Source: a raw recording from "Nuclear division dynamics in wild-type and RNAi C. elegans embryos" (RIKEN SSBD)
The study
A collection of 3D time-lapse recordings of early C. elegans embryos, either wild type (N2) or with one gene silenced by RNAi, made to measure nuclear division dynamics. This is one recording of many and was not chosen for what it shows, so it may be uneventful.

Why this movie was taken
It is one of the listed recordings of embryos after RNAi of hcp-3 (F58A4.3), the gene for the C. elegans centromeric histone H3 variant (CENP-A); wild-type recordings are in the same collection. Imaging is label-free DIC, so no marker reports DNA, spindle or membrane, and grey levels are optical relief. The six panels are six focal planes of the same embryo, 3.5 µm apart, in reading order; a nucleus can pass from one panel to the next. There are 180 frames, 40 s apart, 0 to 119.3 min, at 0.158 µm per pixel. Time since fertilisation is not recorded, and anterior is not marked. Each frame was shrunk and divided by its median brightness, so overall brightness changes between frames are not meaningful. 23 frames are missing from this copy and appear black. Material between or outside the six planes is not seen.

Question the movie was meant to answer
When, where and how do the nuclei divide in an early embryo after hcp-3 RNAi, and does this differ from wild type?

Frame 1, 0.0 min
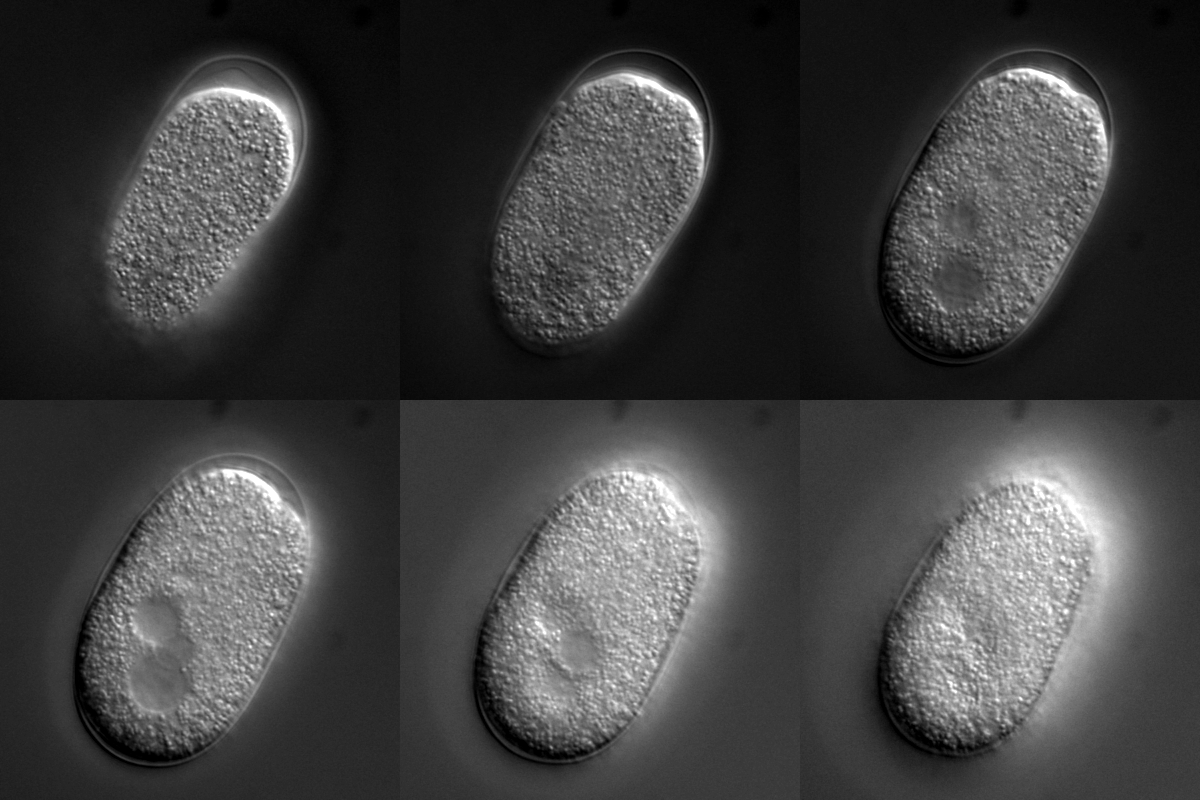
The system is a one-cell C. elegans embryo inside its eggshell, seen just before its first mitosis. Yolk granules give the cytoplasm its rough relief, and nuclei show as smooth discs because they exclude granules. Normally the oocyte pronucleus migrates to meet the sperm pronucleus in the posterior half. The pair then centres and rotates with its centrosomes, and an asymmetrically placed spindle divides the zygote into a larger AB and a smaller P1.

HCP-3 (CENP-A) marks centromeric chromatin and is the base on which kinetochores assemble. In other work, embryos lacking it fail to align and segregate chromosomes, and the spindle poles separate too early, while centrosomes and cytokinesis still operate. The test is therefore whether nuclei re-form correctly after each division.

Here the zygote is undivided, with no furrow, and its nuclear envelopes are intact. The pronuclei lie close together near one end, which is probably posterior, so they are at or near meeting. Two discs nearly touch in the third and fourth planes, and a third smooth disc lies beside and between them in the fifth. This suggests three nuclei rather than the usual two. An extra maternal nucleus from faulty meiosis could explain it, but one frame cannot show its origin.

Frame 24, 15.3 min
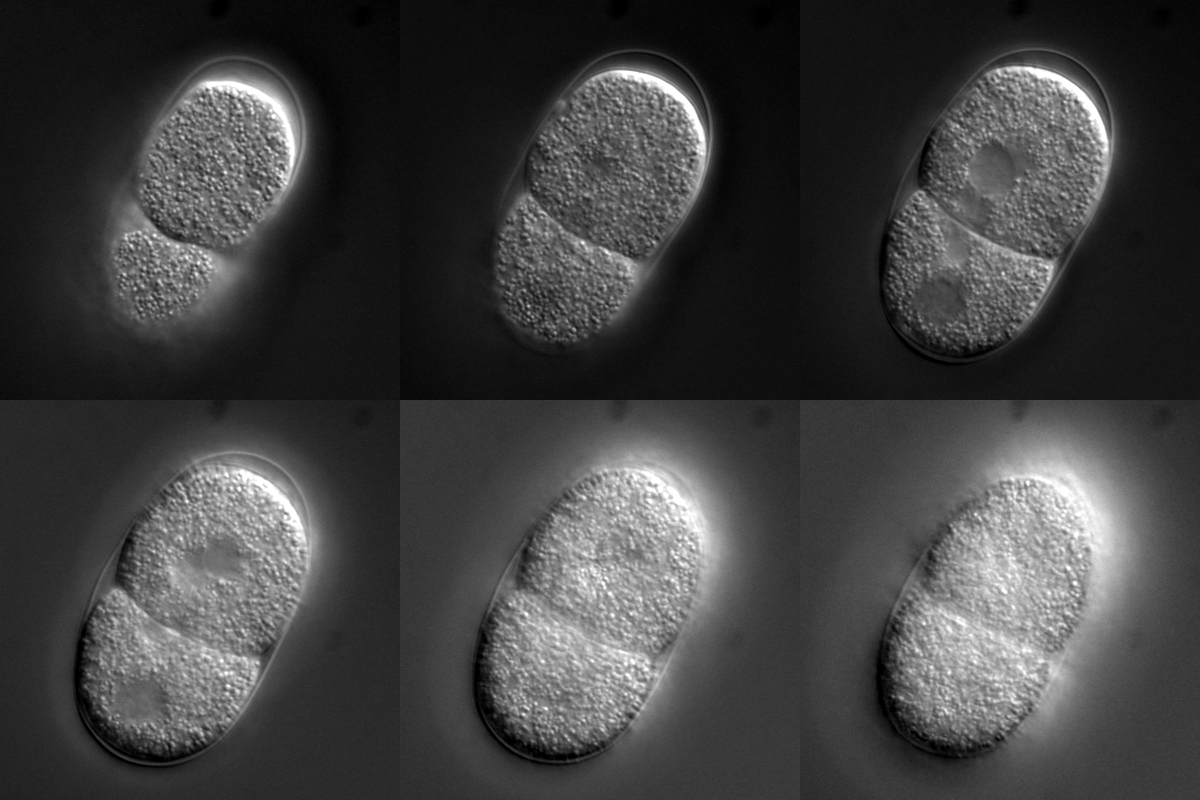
The zygote completes its first division on an outwardly normal schedule, but its nuclei re-form abnormally. The pronuclei are centred by 2.7 min, with discs spread over three planes, still consistent with an extra nucleus. No discs remain by 5.3 min, so the envelopes have broken down and mitosis is under way. The furrow indents one flank by 7.3 min and both by 8.7 min, and a complete boundary separates the cells by 10.0 min. The larger AB and smaller P1 support the posterior assignment, so polarity, spindle positioning and cytokinesis still work.

Small discs appear on both sides of the new boundary by 10.7 min, and by 12.7 min AB holds at least three separate bodies over three planes, where wild-type AB re-forms one round nucleus. By 15.3 min AB's bodies have gathered into a main disc plus a smooth patch toward the boundary, with an irregular clear area one plane deeper. P1 has a rounded nucleus and a separate patch against the boundary. These facing patches are probably chromatin left between the poles and split by the furrow, as expected without working kinetochores, though DIC cannot show DNA.

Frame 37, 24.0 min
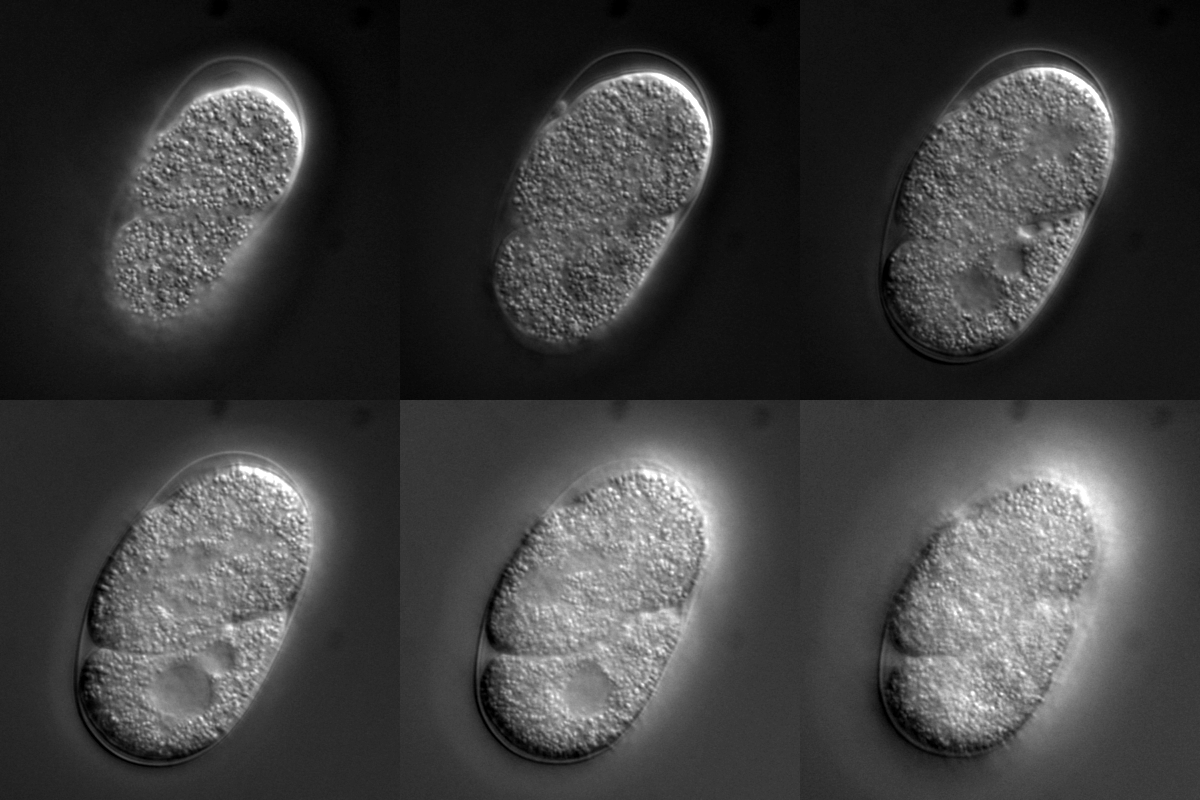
AB enters its second mitosis while P1 is still in interphase or prophase, so the embryo keeps the normal order in which AB leads P1. AB's nuclear material rounds up and moves toward the cell centre by 20.0 min. It fades at 21.3 min and is gone by 22.7 min, indicating nuclear envelope breakdown. By 24.0 min, AB has lengthened obliquely and smooth areas lie toward its opposite sides, probably the regions around separating spindle poles. No AB furrow is clear yet. The AB–P1 boundary has tilted, with AB bulging posteriorly along one flank and P1 reaching forward along the other, probably because the elongating AB is confined by the eggshell.

P1's main nucleus enlarges, and a smaller smooth body persists beside it, toward AB. This supports the earlier reading of missegregated chromatin enclosed in its own envelope. AB's smaller patch also stays beside its main nucleus until at least 18.0 min and is no longer distinct by 21.3 min; it may have merged with it or left these planes. The cell cycle clock therefore appears to run on despite the abnormal nuclei.

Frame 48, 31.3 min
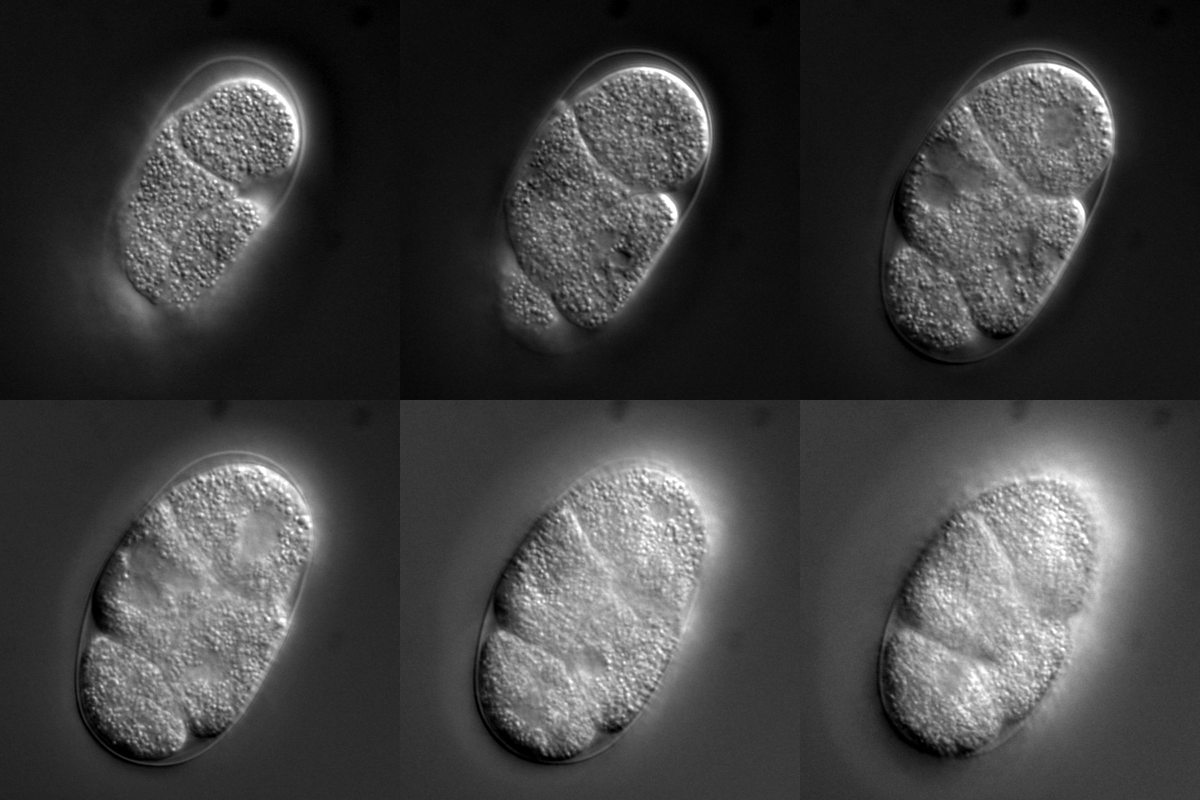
The embryo completes its second round of division and reaches the four-cell stage, still on the normal plan but with irregular nuclei. The AB furrow is well advanced by 25.3 min, when P1 still has a nucleus. That nucleus fades around 26.7 min and is gone by 28.0 min, 5–6 min after AB's. In wild-type recordings the lag is only about 1–3 min, so P1 is late here. Replication stress delays P1 more than AB in other work (PMC5058509), so damaged or missegregated chromatin could act through that checkpoint, but a second hcp-3 RNAi embryo lags no more than wild type. P1 furrows by 28.7 min, cutting off a smaller P2 at the posterior tip.

ABa lies anterior and P2 posterior, with ABp and EMS flanking each other between them, so polarity, spindle orientation and cytokinesis still work. By 31.3 min ABa has re-formed a fairly round nucleus over two planes. ABp instead has uneven, lobed clear areas, and EMS has several patches, some perhaps not nuclear. P2's nucleus is not clear. Unequal, fragmented nuclei in sister cells fit chromatin divided without kinetochores, although ABp and EMS may simply still be re-forming theirs.

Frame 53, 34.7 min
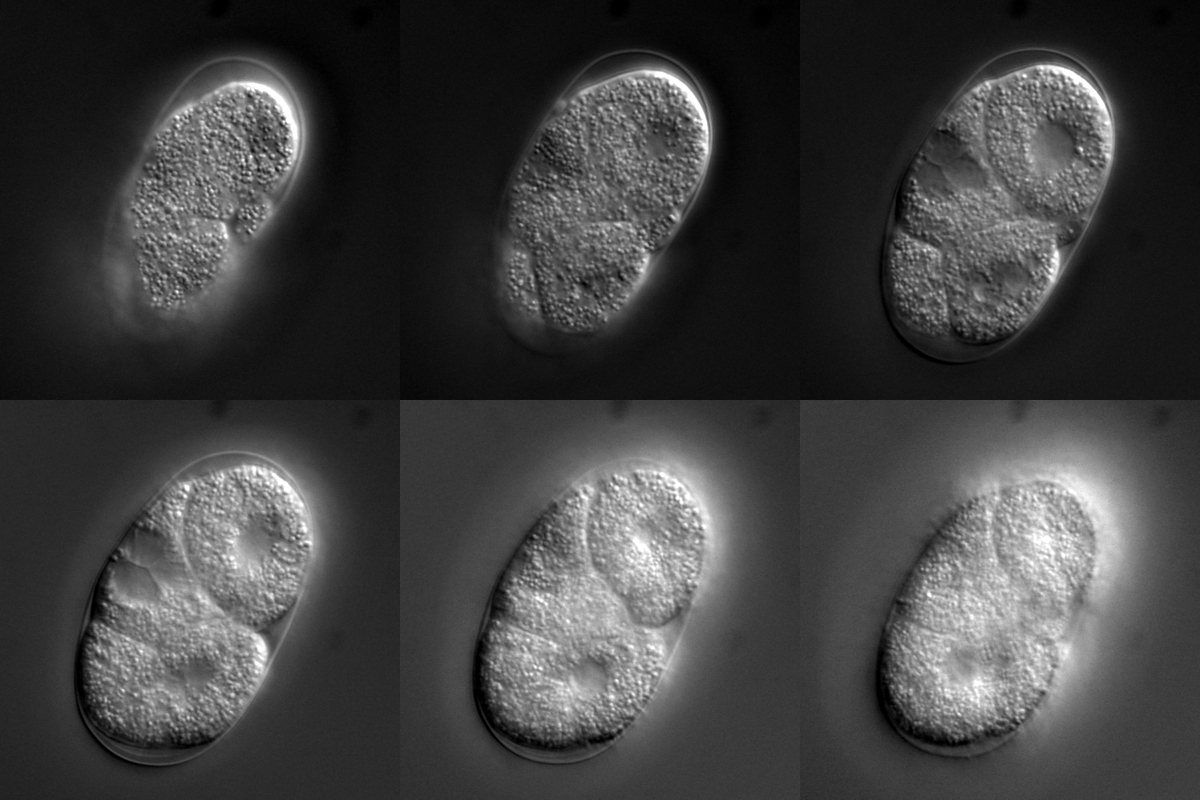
The four-cell embryo is in interphase, its re-formed nuclei swelling while its cells shift against one another. ABa's nucleus becomes large, round and central, spanning several planes. ABp instead holds three adjoining lobes at 32.7 min and two main bodies pressed together by 34.7 min, with thin partitions between them. This persistence weakens the idea that ABp was merely still re-forming its nucleus, and fits unequally divided chromatin enclosed in separate envelopes or lobes. EMS likewise holds at least two small patches in the third plane.

ABp extends between ABa and the posterior cells as ABa rounds up. At 32.7 min the EMS–P2 boundary runs through the second to fifth planes, with EMS's nucleus on one side and a small P2 nucleus on the other in the two deepest planes. By 34.0 min the cleft remains only in the second and third planes. EMS has probably slid over P2, tilting their interface, and the deeper nucleus keeps its place, so it is probably still EMS's. Partial furrow regression, perhaps caused by trapped chromatin, is a less likely alternative.

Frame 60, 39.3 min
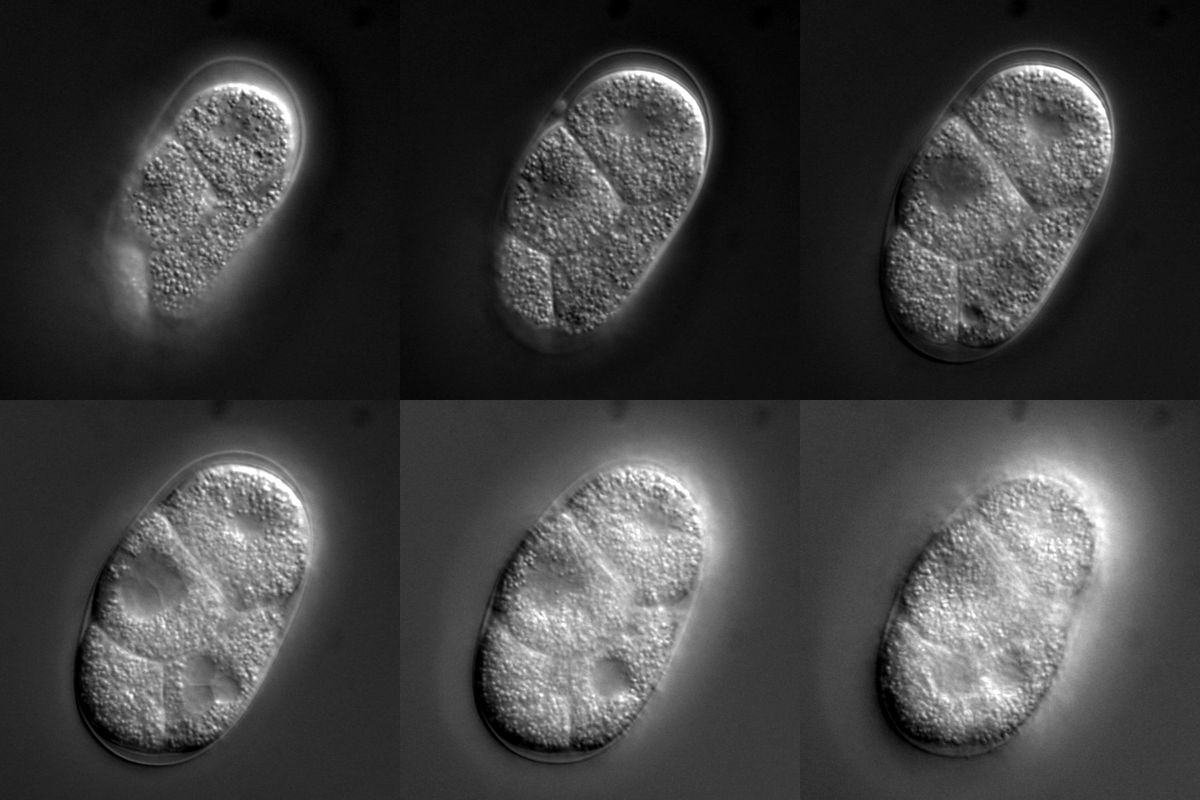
ABa enters its next mitosis while ABp, which is normally nearly synchronous with it, still has nuclear envelopes. ABa's large nucleus blurs after 38.0 min and by 39.3 min leaves only small, irregular granule-poor areas over several planes. This fits envelope breakdown about 16–17 min after AB's, against 13–14 min in two wild-type recordings, with the clear areas perhaps around spindle poles. ABp's two bodies swell into one broad profile crossed by faint partitions, so they probably remain separate compartments pressed together. Unequally divided chromatin may delay ABp, but the lag so far is too short to prove it.

EMS now clearly holds a cluster of partitioned lobes rather than one round nucleus, another product expected of failed segregation. The EMS–P2 boundary returns through the fourth and fifth planes, making furrow regression unlikely and confirming that the fifth-plane nucleus is EMS's. A smooth area on P2's side in the deepest plane is probably P2's nucleus. ABa and ABp meanwhile flatten against each other along a straight interface, consistent with crowding inside the eggshell.

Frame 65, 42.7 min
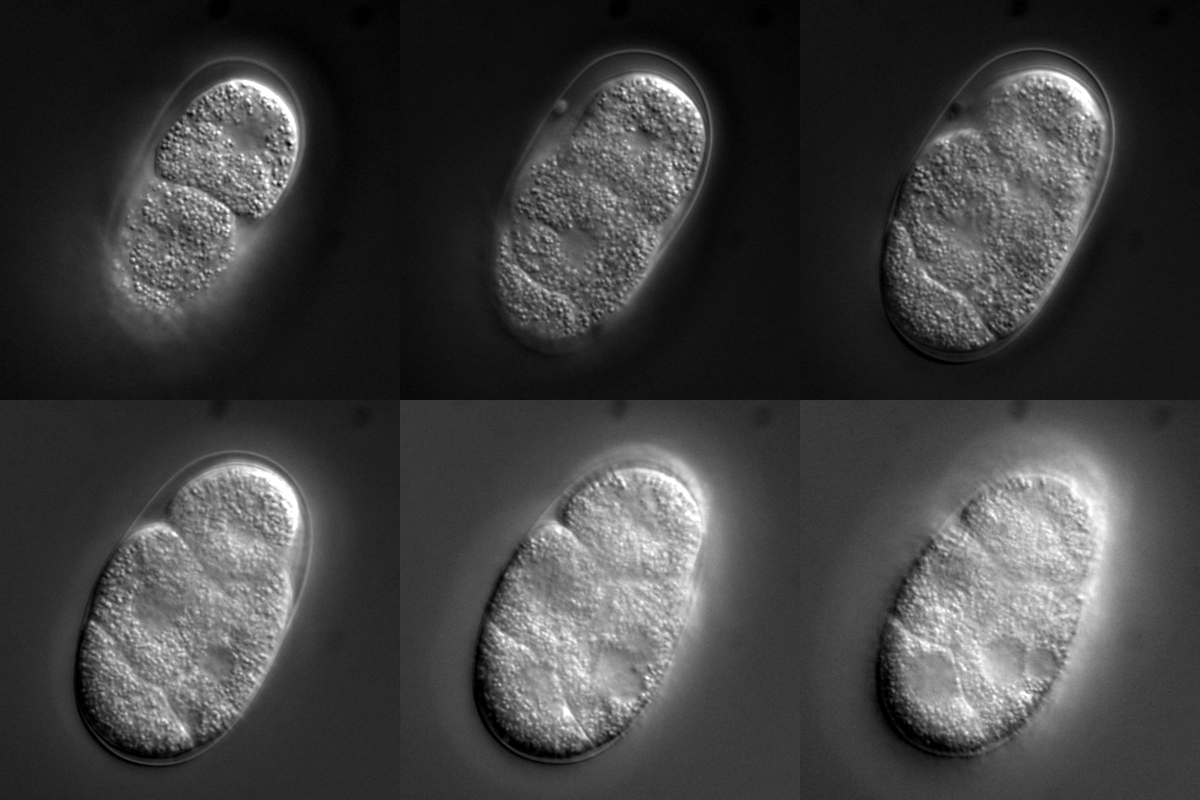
ABa proceeds through mitosis and ABp now joins it, about 2–3 min later. In two wild-type recordings this pair enters within about 1.5 min, so ABp's abnormal nucleus may delay entry slightly but does not block it. ABp's partitioned nuclear profile is still clear at 40.0 min, blurs from 40.7 min and leaves only ill-defined granule-poor areas by 42.7 min, fitting envelope breakdown.

ABa rounds up and draws away from the anterior eggshell, probably through cortical tension. Its granules radiate around a smooth centre in the uppermost plane by 41.3 min, as around a centrosomal aster. ABa's outline meanwhile blurs in the middle planes, suggesting a spindle, and perhaps an early furrow, oriented through the depth of the stack. AB cells normally divide roughly left–right, but completed cytokinesis is not visible here. ABp also bulges toward the uppermost plane and spreads posteriorly, probably elongating the same way.

EMS retains a lobed nuclear cluster, now deeper, and P2 a large rounded nucleus in the deepest planes, so both still lag the AB cells, preserving the lineage order.

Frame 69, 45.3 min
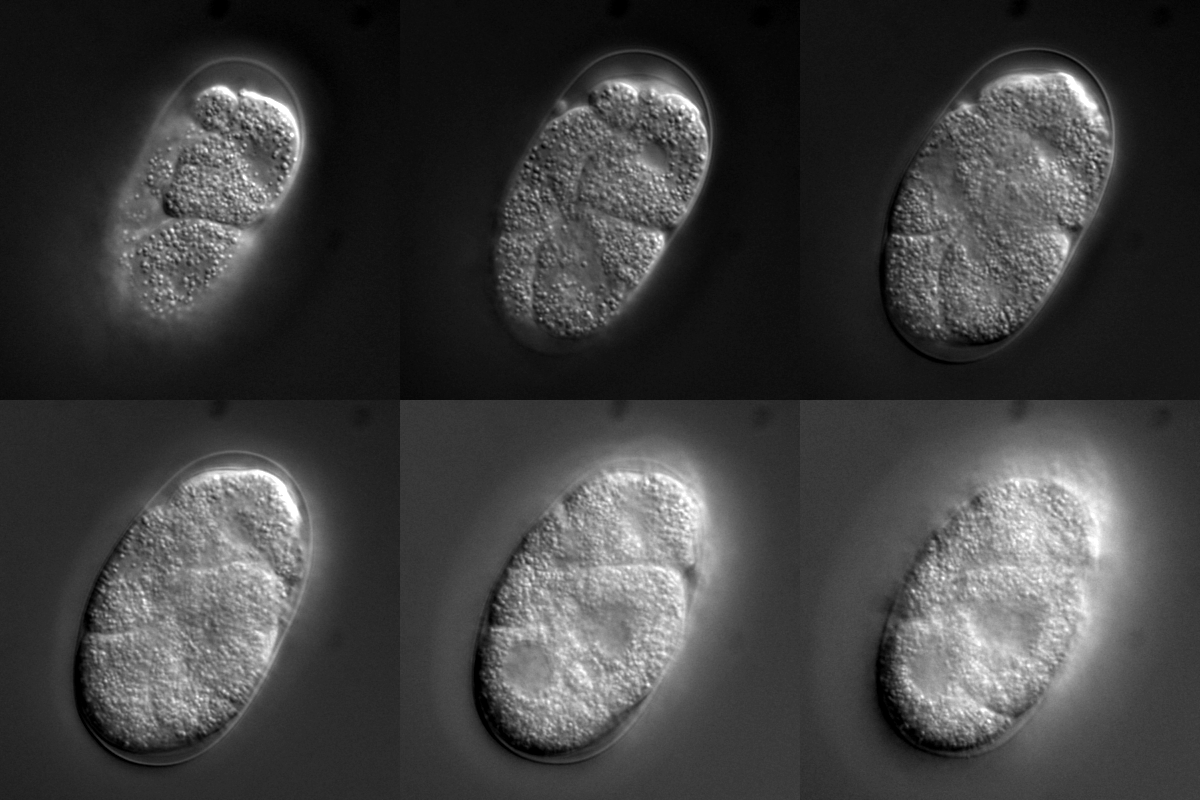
The AB cells are moving from mitosis into cytokinesis and rearrangement, while EMS and P2 remain in interphase or prophase. ABa's cortex becomes highly active: its free edge turns angular by 44.0 min, and granule-filled lobes push into the anterior space by 44.7 min. These are probably blebs driven by contractile cortical tension, which AB cells also show during division in normal embryos. By 45.3 min ABa's upper part has an outline of its own in the second plane and a small smooth disc, probably a re-forming nucleus. Separation from its deeper sister is likely but not directly visible through the depth of the stack.

ABp's upper part sweeps toward the posterior tip, while its deeper flank advances and closes the cleft beside ABa. This opposed movement fits the normal skewing of AB spindles during division, although completed ABp cytokinesis is not resolved.

EMS moves forward beneath ABa's straight border; its lobed nuclear cluster now reads as one broad smooth area, so its compartments may be pressing together or only losing contrast. P2 keeps a rounded nucleus.

